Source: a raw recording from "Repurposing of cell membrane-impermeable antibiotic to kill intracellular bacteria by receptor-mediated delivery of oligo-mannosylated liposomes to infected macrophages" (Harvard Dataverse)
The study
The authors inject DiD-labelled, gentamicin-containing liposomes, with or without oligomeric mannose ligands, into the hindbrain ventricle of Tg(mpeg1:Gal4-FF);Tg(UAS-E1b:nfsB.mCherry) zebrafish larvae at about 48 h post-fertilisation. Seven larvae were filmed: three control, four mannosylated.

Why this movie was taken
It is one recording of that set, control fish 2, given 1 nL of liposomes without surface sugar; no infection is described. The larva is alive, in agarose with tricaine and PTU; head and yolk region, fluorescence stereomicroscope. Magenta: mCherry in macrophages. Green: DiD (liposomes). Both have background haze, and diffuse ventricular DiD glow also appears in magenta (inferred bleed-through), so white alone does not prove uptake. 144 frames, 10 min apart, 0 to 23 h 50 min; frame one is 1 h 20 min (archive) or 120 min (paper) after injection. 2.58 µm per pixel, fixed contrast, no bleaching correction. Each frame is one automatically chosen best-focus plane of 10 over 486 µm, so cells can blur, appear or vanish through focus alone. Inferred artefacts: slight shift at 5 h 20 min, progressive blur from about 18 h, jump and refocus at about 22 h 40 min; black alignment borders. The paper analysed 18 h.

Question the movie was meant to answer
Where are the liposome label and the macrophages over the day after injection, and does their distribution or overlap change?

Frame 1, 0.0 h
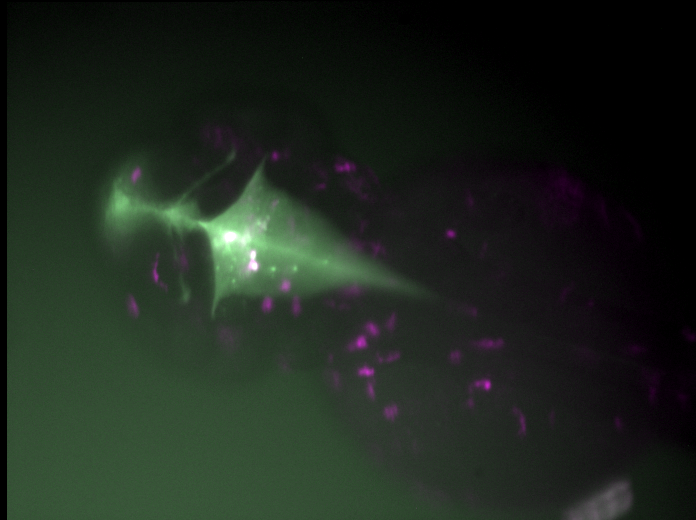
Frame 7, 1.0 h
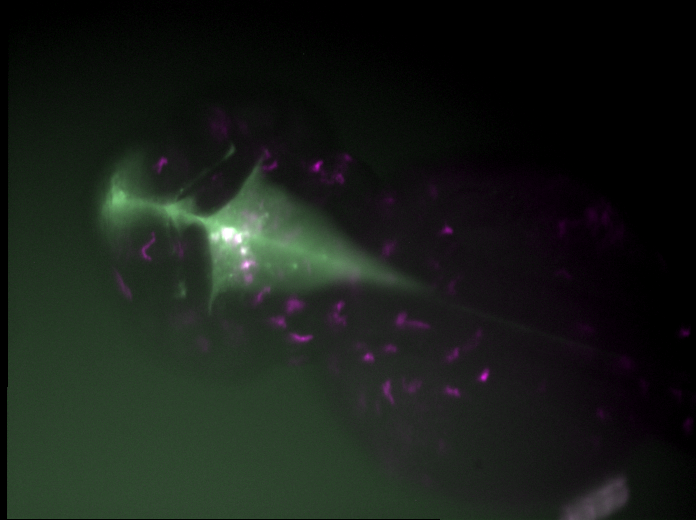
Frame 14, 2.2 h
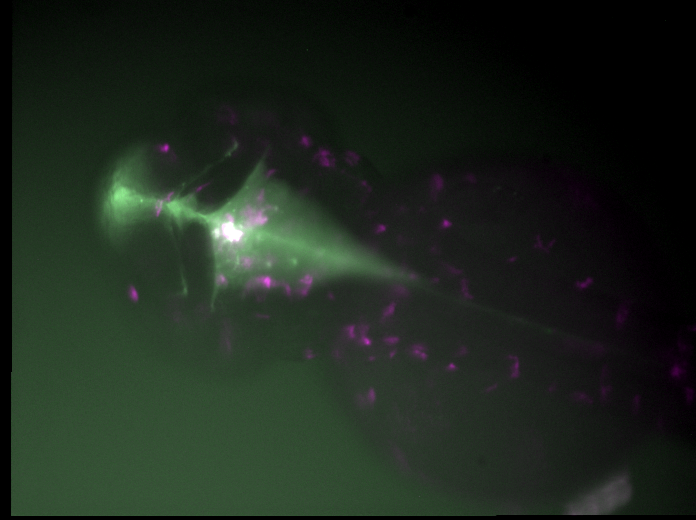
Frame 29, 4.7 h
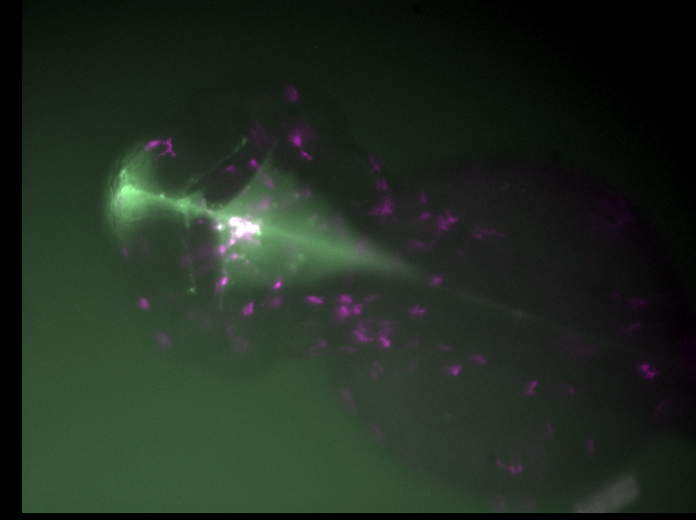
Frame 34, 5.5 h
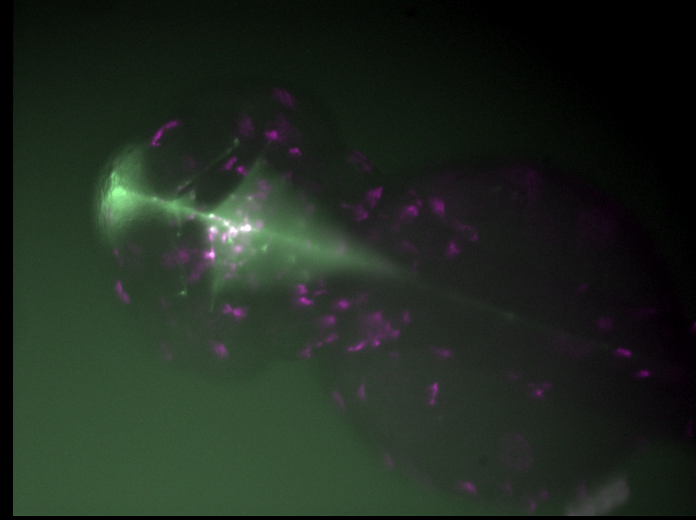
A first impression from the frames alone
Labelled bodies shift from DiD-dominated to mCherry-rich while forebrain DiD stays high. Seen: the compact bodies are saturated in both channels at 0-4.7 h. By 10-12 h the mass has much mCherry in excess of bleed-through, and by 17-19 h most bodies at the ventricle's front tip are mCherry-rich with only dim DiD. Over the first 9 h forebrain DiD rises, so uniform DiD bleaching cannot explain the early part of this shift. Inference: macrophages may be processing, exporting or diluting compact label, unlabelled macrophages may be joining and replacing aggregates, or mCherry may be rising in the cells. Early saturation and defocus after about 16 h limit the ratio. This would be the movie's nearest approach to label turnover at the macrophages, as opposed to loss from the fluid.

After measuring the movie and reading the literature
Free liposome clumps fade; macrophage label loss unproven
In this fish larva's brain ventricle, clumps of liposome dye with no macrophage signal became fewer within the first three to five hours, so a larger share of the remaining clumps lay on macrophages; dye on those macrophages showed no clear loss up to about 16 hours, and the later dimming coincides with the picture losing focus.

Liposomes put into a zebrafish hindbrain ventricle are soon found on macrophages. The first reader saw compact bodies at the ventricle's front pass from DiD-dominated to mCherry-rich and proposed label processing, cell replacement or rising mCherry.

No test here can show the mechanism. Cells were not tracked one by one, each frame is one chosen plane, and the bleaching control failed.

The colour shift exists. Diffuse DiD bleeds into magenta at about 0.585; compact DiD pixels sit near that value for four hours and at 0.7-0.9 until 15 h, rising and falling. Two parts of the description need correcting: macrophage signal above bleed-through is already there by 2 h, and forebrain DiD rises only to about 10 h, then nearly halves by 17-18.5 h.

What changes in fish 2 is mostly who carries the dye. Peaks with DiD alone fall from 19 to 7 per frame by 2.7-5 h; double peaks stay near 7-9. The double share goes from 0.23 to 0.47 and then stays level, against a chance level near 0.1. mCherry per double body is flat, and DiD per mCherry at unsaturated doubles shows no trend, though on only 2-6 bodies per frame and with early clipping. The double share rises in 6 of 6 larvae measured, three given each formulation; in the other five doubles also multiply, as engulfment would predict. In fish 2 engulfment is less well supported than simple loss of free aggregates from view, and plane choice could contribute.

The 16-19 h stage, dim DiD in magenta bodies, is largely optical. Sharpness drops between frames 96 and 97, and DiD falls together in macrophages, DiD-only puncta, forebrain and bath. Blurring sharp frames raised the ratio to 1.0-1.25 in 3 of 4, less than the highest observed, so blur is not the whole account.

Some evidence goes against this reading. The 10-12 h cluster carries less green for its magenta than the early one. DiD per mCherry at doubles falls about 40-50% before the focus step in 3 of 6 larvae (fish 1, 3, 4) but not in fish 2, 6 or 7. Refocused frames after 22.8 h show little DiD on macrophages, in another plane and with a dimmer forebrain. Loss, bleaching, arriving unlabelled cells and plane choice remain open.

The source paper could not be read, and the record reports no such decline. Nearest is PMC13314456: the same line, injected labelled micelles, macrophage uptake and declining label. The main part is ordinary, the late part mostly artefact, and what is left is an uneven decline in 3 of 6 larvae without a known cause.

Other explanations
1. True loss of DiD from macrophages (processing, export, dilution): about 20% for fish 2. For: DiD/mCherry at unsaturated doubles falls about 40-50% in 3 of 6 movies (fish 1, 3, 4) before the 16 h step; in fish 1 ROI median DiD is nearly flat meanwhile (70 to 67); refocused frames at 22.8-23.8 h have low DiD on macrophages (29-36). Against: no fall in 3 of 6 (fish 2, 6, 7); bleaching, dilution by newly arrived unlabelled cells and plane choice not excluded; refocused frames show another plane, and forebrain is also down to about 110.
2. Unlabelled macrophages joining or replacing cells: about 35% as a contributor. For: many mCherry bodies carry no DiD (median DiD at mCherry peaks about 1), and the 10-12 h cluster. Not tracked.
3. Rising mCherry per cell: about 5%. Flat in fish 2; rises in fish 1 (58 to 72), fish 3 (35 to 52) and fish 4 (36 to 52).
4. Bleaching: about 10% as main cause. Forebrain rises to 10 h, but inflow or focus could offset bleaching; not excluded later, when forebrain falls.
5. Clipping and brighter fluid early: certain contributor. Saturation collapses in both channels at 5.3-6 h, at the known shift.
6. Defocus as main cause of the 16-19 h appearance: about 75%.

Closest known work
Nearest: PMC13314456 (opened, passages). Same mpeg1:Gal4; UAS:nfsB-mCherry line; injected BODIPY-labelled micelles; label at the tail-muscle site declines over 48 h, macrophages internalise micelles, and the authors suggest immune clearance. Differs: site, particle, age, endpoint imaging. Left as new here: only the 10-min time course in the ventricle and the uneven decline of DiD per macrophage area (3 of 6 movies), cause unknown.
PMC7371701 (opened, passages): intravenous liposomes taken up by zebrafish macrophages; circulation, not ventricle.
PMC9665412 (opened, passages): fibres that evade zebrafish macrophages.
PMC7402323 (opened, passages): liposome label in macrophage-like cells rises to 24 h; dye in liposomes loses fluorescence on storage at 25-37 C.
PMC8399891 (opened, passages): DiI retention and leakage from PLGA particles.

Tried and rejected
Stationary midbrain DiD punctum as bleaching control: too weak (7-10 falling to 3), overrun by macrophages at 10.5-11.8 h. Refocused end frames: other plane and position, forebrain also low; they go against my reading but are not decisive. Area-based DiD/mCherry and per-body G/E disagree for fish 7 (0.50 to 0.37 against flat) and partly for fish 1 (0.19 to 0.16 against 0.92 to 0.49); the per-body values select DiD peaks. The focus step at frames 96-97 is clear in sharpness for fish 1, 2 and 3, less clear in fish 4, absent in fish 6, and the fish 7 output was cut off, so it is not common to all. Checks ended in formatting errors after printing the rows used; checks were truncated. Single-body tracking was not attempted: the cluster merges and splits between 10-min frames.

Could the data's making produce the result? Single-plane selection and projection can fake overlap and hide puncta. Shifted-map chance (0.08-0.11 in fish 2) argues against random overlap, but plane choice could still lower the DiD-only count, and the stacks were not available to test it.

